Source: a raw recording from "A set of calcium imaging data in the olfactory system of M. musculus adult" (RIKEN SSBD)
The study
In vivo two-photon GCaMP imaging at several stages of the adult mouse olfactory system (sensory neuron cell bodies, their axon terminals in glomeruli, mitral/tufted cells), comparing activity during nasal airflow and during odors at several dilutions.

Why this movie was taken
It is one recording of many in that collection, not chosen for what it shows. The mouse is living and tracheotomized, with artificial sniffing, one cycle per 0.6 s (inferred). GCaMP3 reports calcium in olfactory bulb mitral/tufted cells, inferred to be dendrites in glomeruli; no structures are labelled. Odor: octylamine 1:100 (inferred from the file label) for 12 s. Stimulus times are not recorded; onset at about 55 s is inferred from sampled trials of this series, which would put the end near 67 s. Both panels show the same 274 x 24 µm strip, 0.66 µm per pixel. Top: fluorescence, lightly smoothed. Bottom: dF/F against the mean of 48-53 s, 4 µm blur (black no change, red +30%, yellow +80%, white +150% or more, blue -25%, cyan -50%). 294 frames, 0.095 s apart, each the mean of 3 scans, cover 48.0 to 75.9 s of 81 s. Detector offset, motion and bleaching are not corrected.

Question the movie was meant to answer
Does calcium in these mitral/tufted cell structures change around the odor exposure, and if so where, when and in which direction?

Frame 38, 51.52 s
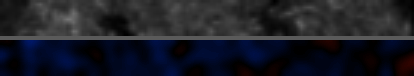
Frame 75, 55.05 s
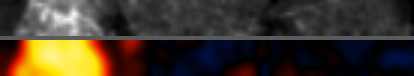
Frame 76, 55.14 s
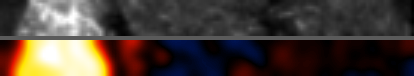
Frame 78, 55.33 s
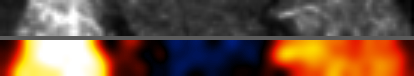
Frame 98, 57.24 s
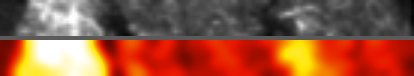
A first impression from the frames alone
The sniff-phase order between glomeruli stretches from zero to nearly half a cycle, and keeps lengthening after odor. From the notes' traces: the first and middle stretches pulse together in plain air, the middle lags by about 0.1 s during odor, and by about 0.23-0.28 s afterward; the far end goes from about 0.2 s to 0.30-0.35 s. The lag steps at the dim gaps. By 75.90 s the first glomerulus is in a trough while the others peak. Known: odor identity and concentration can shift response latency within a sniff. Inference: thinning odor, receptor-dependent latency or interglomerular inhibition may lengthen the lags. The stepwise lengthening after odor is not explained by the background.

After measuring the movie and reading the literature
Two of three glomeruli pulse later after odor
In one patch of a mouse olfactory bulb, in 4 of 4 recordings, two glomeruli began peaking about 0.10-0.16 s later in each 0.6 s artificial sniff when the odor apparently ended and stayed late to the end of the excerpt about 8 s later, while a neighbour shifted by only about 0.02 s and drifted back; why is not known.

The tests that would settle this could not be run: no sniff or odor trace, air-only trial, other dilution or second animal was available. Odor end at about 67 s and the sniff clock are inferred.

Three territories, probably glomeruli, pulse at the 0.6 s rhythm assigned to artificial sniffing. I fitted phase in this movie and three repeats of the same field. The core repeats in 4 of 4 trials. The first territory (A) leads the middle one (B) by 20±8 ms in air, 99±6 ms late in odor, 247±5 ms after the presumed offset and 272±8 ms at the end. The far territory (C) trails A by 211±5 ms, then 313-331 ms. C barely pulses in air.

It is not one stretching order. Against a constant clock, A advances 64±7 ms from air to odor while B hardly moves. After odor B is delayed 153±7 ms and C 107±7 ms, and A by 5±1 ms over 69-72.4 s. The B-C lag shrinks. The A-B lag is longer early in odor than late. The slow lengthening afterwards is mostly A drifting earlier.

Some results cut against a clean story. A is 13-26 ms late just after the gap in all four trials, and loses a peak in two. B shows one long interval in all four; C does in two and loses a peak in the other two. The step is therefore placed only within 1-1.5 s. Subtracting the weak dark-gap signal reduces C's delay to 75-95 ms but leaves B's.

Processing does not explain the step. Three-scan averaging acts equally on all territories and the fit recovers known lags. Gamma has no effect, and sniff-locked image shift is at most 0.03 µm in all four trials. Blur could mix neighbours, but phase is flat within territories and jumps at borders. The excerpt ends at 75.9 s, so duration beyond about 8 s is unknown. A sniffer reset would move all three equally.

Mechanism is untested. A's advance resembles the mitral-cell phase advance in PMC7378796, the nearest paper opened. Thinning odor gives the right direction but small shifts for a three-fold drop (PMC4672005); the drop here is unknown. At matched pulse size B is still 151-164 ms later after odor, so pulse size alone is not the cause. Adaptation, inhibition and odor released in the reverse airflow remain open.

What may be new is the lasting delay of two of three territories after odor, in one field. The likely source, Iwata and colleagues 2017, could not be read and may already show it.

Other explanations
1. Sniffer reset or pause at valve switching. For: all dim at 67-68 s; A loses a peak in 2 of 4 trials and C in 2 of 4; a transient common delay of ~20 ms is possible. Against: a reset moves all equally; lasting shifts are A 5, B 153, C 107 ms and B-C changes by ~50 ms. Sole cause: 0.03. A changed sniff waveform without reset is untested.

2. Residual odor released in the opposite airflow phase. For: B and C end near antiphase to A. Against: 0.41-0.45 versus ~0.55 cycle, so glomerular differences are needed too. Untested. 0.2.

3. Lower concentration alone. For: direction for B and C, and A's brief delay. Against: literature size (weakly), A's later drift, B's late phase at matched amplitude. 0.2.

4. Inhibition of B and C by A. For: near-antiphase; B is late just after onset, when A is strongest. Against: late phase persists as A fades. Untested. 0.15.

5. Calcium waveform or saturation. Against: trough, steepest rise and peak shift together on average (trial scatter of steepest rise is up to 28 ms for B and C); amplitude-matched B shift. 0.05.

6. Motion, focus, scatter. Against: no sniff-locked shift >0.03 µm in 4 of 4, spatial pattern stable in odor and after. Against my reading: the gaps carry weak rhythms, and gap subtraction cuts C's delay to 75-95 ms, B's not. Axial focus lacks a calcium-independent test. 0.03.

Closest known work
NEAREST OPENED: PMC7378796 (passages): sniff-locking of mouse sensory and mitral/tufted cells; states that mitral cells use phase advance in odor responses (citing Fukunaga 2012, Igarashi 2012). Same: A's advance at onset. Left as new here: the delay of two of three territories after odor, to a phase that for B is neither its air nor its odor phase. Not seen in the passages read.
PMC4672005 (opened, passages and part of Results): lower concentration delays mitral/tufted responses by milliseconds; adaptation acts like dilution. Same: direction. Differs: size, single units, awake.
PMC6397952 (opened, passages): some mitral/tufted cells respond to concentration decrements, read from spike count per sniff. Differs: not a lasting phase step.
PMC12236928 (opened, passages): glomerular latency ranking can change with concentration. Differs: no offset phase in the passages.
PMC8059884 (opened, passages): diverse inhalation-linked glutamate signals, some outlasting odor.
PMC6325545 (opened, passages): sniff waveform and concentration shift latencies.
PMC13116878 (opened, passages): cites Iwata 2017 for airflow-driven glomeruli.
PMC4208450, PMC3626767 (not opened): retronasal input, relevant to rival 2.

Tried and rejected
Uniform stretching of the order: rejected, B-C shrinks in 4 of 4 and A-B dips during odor. Common clock reset as sole cause: rejected. Frame averaging or gamma as cause: rejected. Lateral motion: rejected, 4 of 4. Phase set by amplitude alone: rejected for B; too few windows for C. My own earlier claims that A's peaks are regular across the gap and that B and C step in one cycle: narrowed. Zero lag for C in air: not measurable. Could not be run: unaveraged scans, flow or odor trace, calcium-independent focus, other odors, dilutions, animals.

